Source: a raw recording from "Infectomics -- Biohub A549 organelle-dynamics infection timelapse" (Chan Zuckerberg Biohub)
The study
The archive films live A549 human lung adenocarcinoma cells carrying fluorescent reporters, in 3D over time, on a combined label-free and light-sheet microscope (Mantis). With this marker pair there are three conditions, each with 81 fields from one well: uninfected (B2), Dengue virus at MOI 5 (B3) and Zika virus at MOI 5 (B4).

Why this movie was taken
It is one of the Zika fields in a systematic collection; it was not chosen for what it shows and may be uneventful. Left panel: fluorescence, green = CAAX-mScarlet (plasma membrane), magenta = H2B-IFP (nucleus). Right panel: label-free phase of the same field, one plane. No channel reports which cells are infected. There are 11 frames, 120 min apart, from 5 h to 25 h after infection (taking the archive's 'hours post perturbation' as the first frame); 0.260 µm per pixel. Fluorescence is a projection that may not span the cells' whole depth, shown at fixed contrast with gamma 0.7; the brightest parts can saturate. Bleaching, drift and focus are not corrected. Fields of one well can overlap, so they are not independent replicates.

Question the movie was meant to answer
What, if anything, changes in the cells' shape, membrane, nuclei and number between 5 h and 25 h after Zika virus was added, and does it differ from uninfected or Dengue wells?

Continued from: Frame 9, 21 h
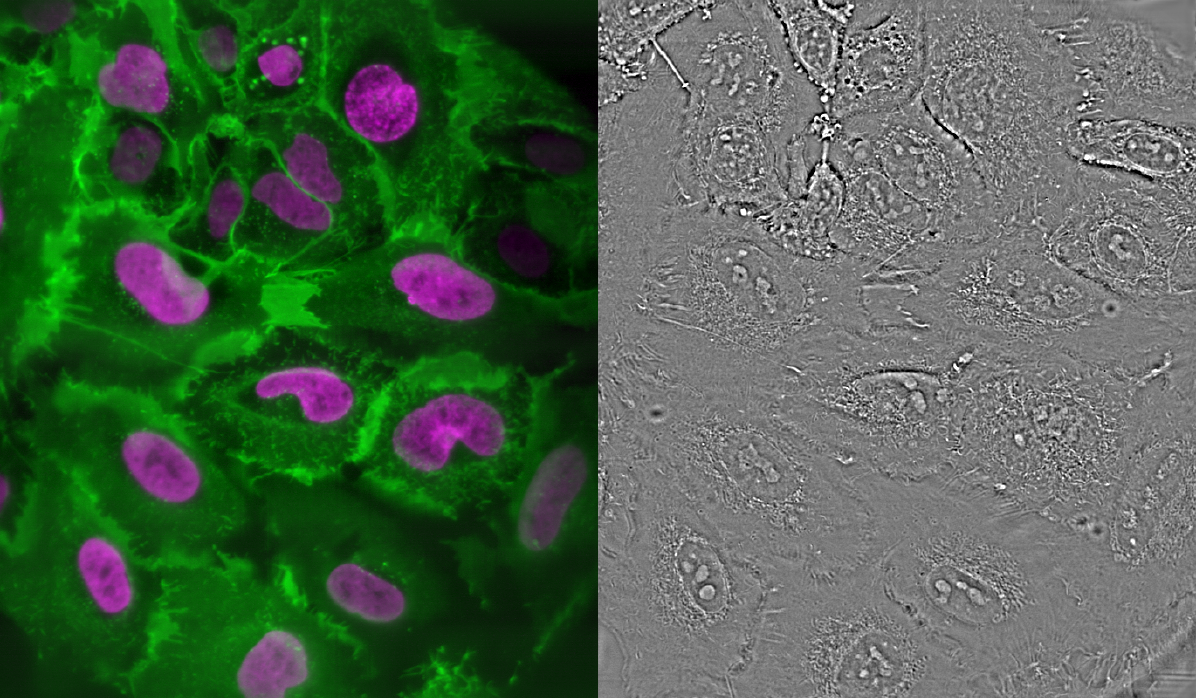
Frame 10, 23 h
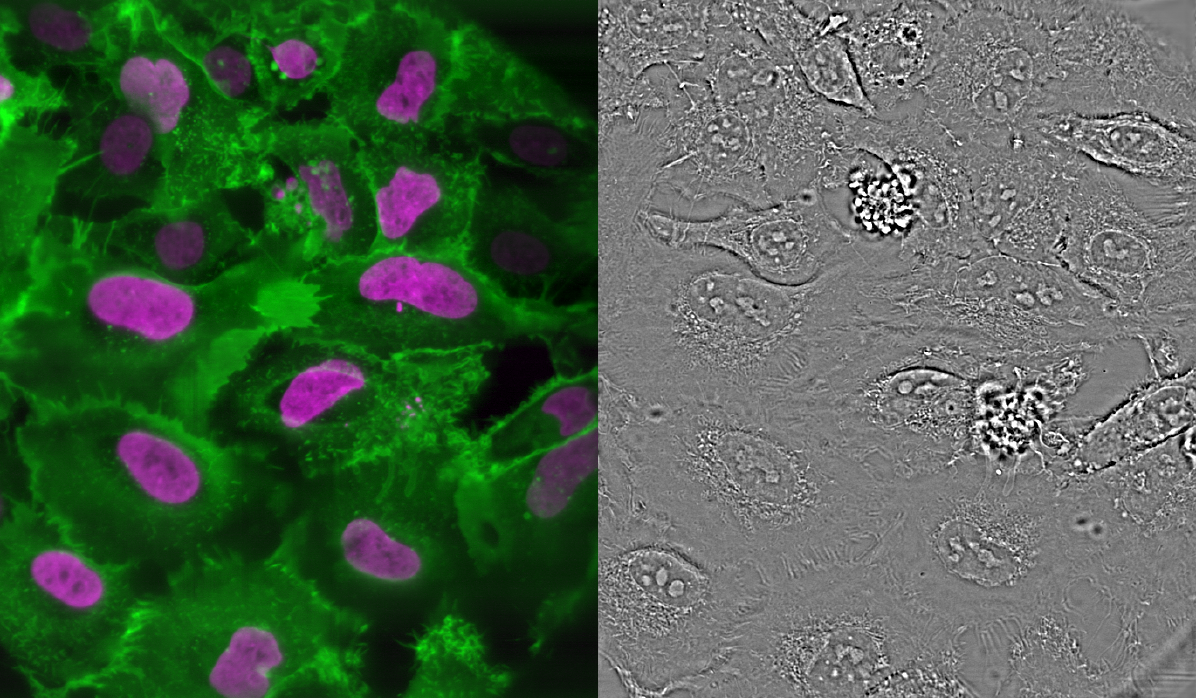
Two cells have died within these two hours, the movie's first clear deaths and probably apoptotic: each has become a tight cluster of refractile blebs in phase, with small H2B fragments among CAAX-positive vesicles, as expected when caspases drive nuclear fragmentation and membrane blebbing. One was almost certainly the lower-right neighbour with the persistently cleft nucleus, which has gone, and bare substrate has opened nearby. The other was probably one of the 17 h daughters; a single dim, streaked nucleus remains beside its remains. The timing would fit Zika cytopathology: A549 cultures given Zika at MOI 1 began to round and lose impedance at about 24 h (PMC9431523). The cleft may have been an early sign, but mitotic, light or spontaneous death fits too.

The prophase cell has divided: two bright, irregular nuclei now lie about 29 µm apart, so death and division coexist. The phase strand is gone, and the lower compact cell has moved about 14 µm away, alive and with an intact nucleus. The central nucleus has lost its deep hollow, again reversibly, under an apparent CAAX fold.

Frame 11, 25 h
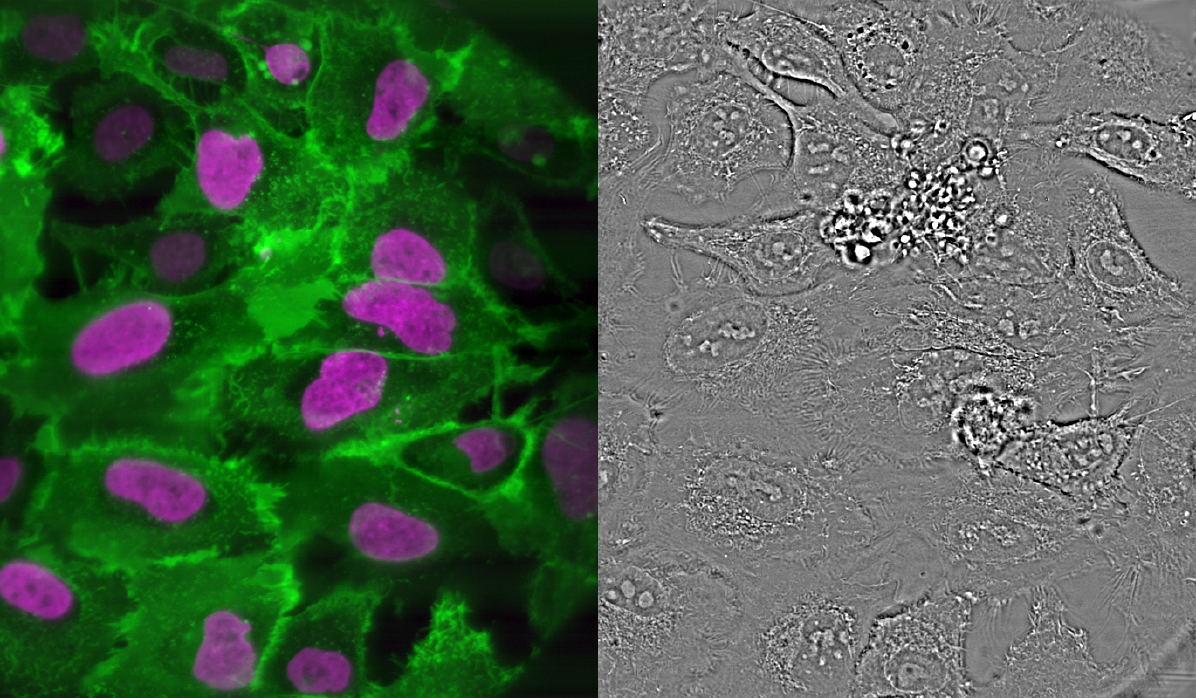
Death has probably spread to the sister of the upper dead cell. Her dim, streaked nucleus has gone, and the refractile remains beside it have grown into a broader field of blebs and vesicles, more than one disintegrating cell would easily supply. Little H2B signal remains there, so chromatin may have been degraded or debris lifted out of the imaged volume. Loss of both 17 h daughters would fit a defect inherited through mitosis, but also infection or light damage.

Survivors are moving in. The lower corpse has shrunk, and a compact cell from the right has moved about 25 µm into the vacated space beside it, rimmed by CAAX-rich edges; a bright nucleus has advanced about 28 µm toward the upper remains. The 23 h daughters have separated to about 41 µm with smoother nuclei, so that division appears successful.

The compact cell at the top still trails a straight H2B thread nearly 30 µm long, although its sister has left the field. Its survival with dark perinuclear spots shows the bridge was not promptly lethal. The central nucleus has broadened and gained a notch, again a shape fluctuation.

Late deaths amid continued motility and division are compatible with Zika, but attributing them needs an infection marker.

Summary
A549 cells form a loose, motile sheet, in which actin-driven lamellae and shifting contacts move the cells and squeeze or bend their nuclei. One cell was in mitosis at 5 h and had made two daughters by 7 h, but a chromatin bridge joined their nuclei at 9 and 11 h and stretched as they migrated apart; one daughter still trailed an H2B thread at 25 h. Other divisions were probable around 9 and 13 h, and clear by 17 and 23 h, the last after apparent prophase at 21 h. Two large nuclei separated by a CAAX edge at 5 h shared one cytoplasmic zone by 9 h, suggesting fusion or overlap, and travelled together until they had almost left by 21 h. The central cell's nucleus repeatedly indented and recovered, so deformation alone did not mark irreversible damage; its lower-right neighbour kept a cleft from about 13 to 21 h. By 23 h two cells had died, probably by apoptosis: almost certainly that neighbour and probably one of the 17 h daughters. By 25 h her sister had probably died too, while nearby cells moved into vacated space.

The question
Within this field, shape and membrane edges changed mostly as expected for migration and crowding. Nuclei deformed, often reversibly, and the sharp early H2B dimming also occurs in uninfected and Dengue fields, so it is probably bleaching or imaging. The field holds roughly twenty nuclei at both 5 and 25 h, but division, death and traffic across its edges prevent a growth estimate. Local death at 23–25 h is the clearest late change; division by 23 h shows no general mitotic arrest. Comparison is only anecdotal. Two uninfected fields showed mitoses and no clear blebbing corpse, but did show kidney-shaped nuclei with granules in the hollow, so that shape is not a Zika sign. One Dengue field had refractile, blebbing bodies from 9–13 h and more by 25 h; two other Zika fields had refractile clusters from 17–19 h. This suggests more death with virus, but the fields are few, deaths were not counted blind, and no cell's infection status is known.

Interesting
1. The bridged daughters were probably born with unseparated chromosomes. The thread remains about 18 h after mitosis, beyond the roughly 10 h median lifetime reported for such bridges in other cells (PMC7347108), though by 25 h it may be a broken stub. Confidence in the bridge is high; a link to Zika is unsupported. Counting bridges per division in all wells, with BAF and 53BP1 reporters, would test it.

2. Both 17 h daughters were probably lost within eight hours, and the cell with the persistent cleft died too. This could reflect inherited DNA damage, infection or light damage. Confidence is moderate, since the sister's death is inferred from debris. Lineage tracking with caspase, ER and NS3 or dsRNA labels, in infected and uninfected wells at varied light doses, could separate these.

3. The compact bridge daughter at the top gained bright CAAX bodies and dark, round perinuclear spots in phase by 21 h, still present at 25 h. These may be fluid-filled vacuoles; another Zika field has cells with much larger perinuclear vacuoles from about 19 h, and Zika causes ER-derived vacuolation in some other cells (PMC6971992). Macropinosomes, swollen endosomes or a response to the bridge are equally possible here. Confidence in the spots is moderate, in a viral cause low. ER and endosome markers, dextran uptake and viral staining would distinguish them.

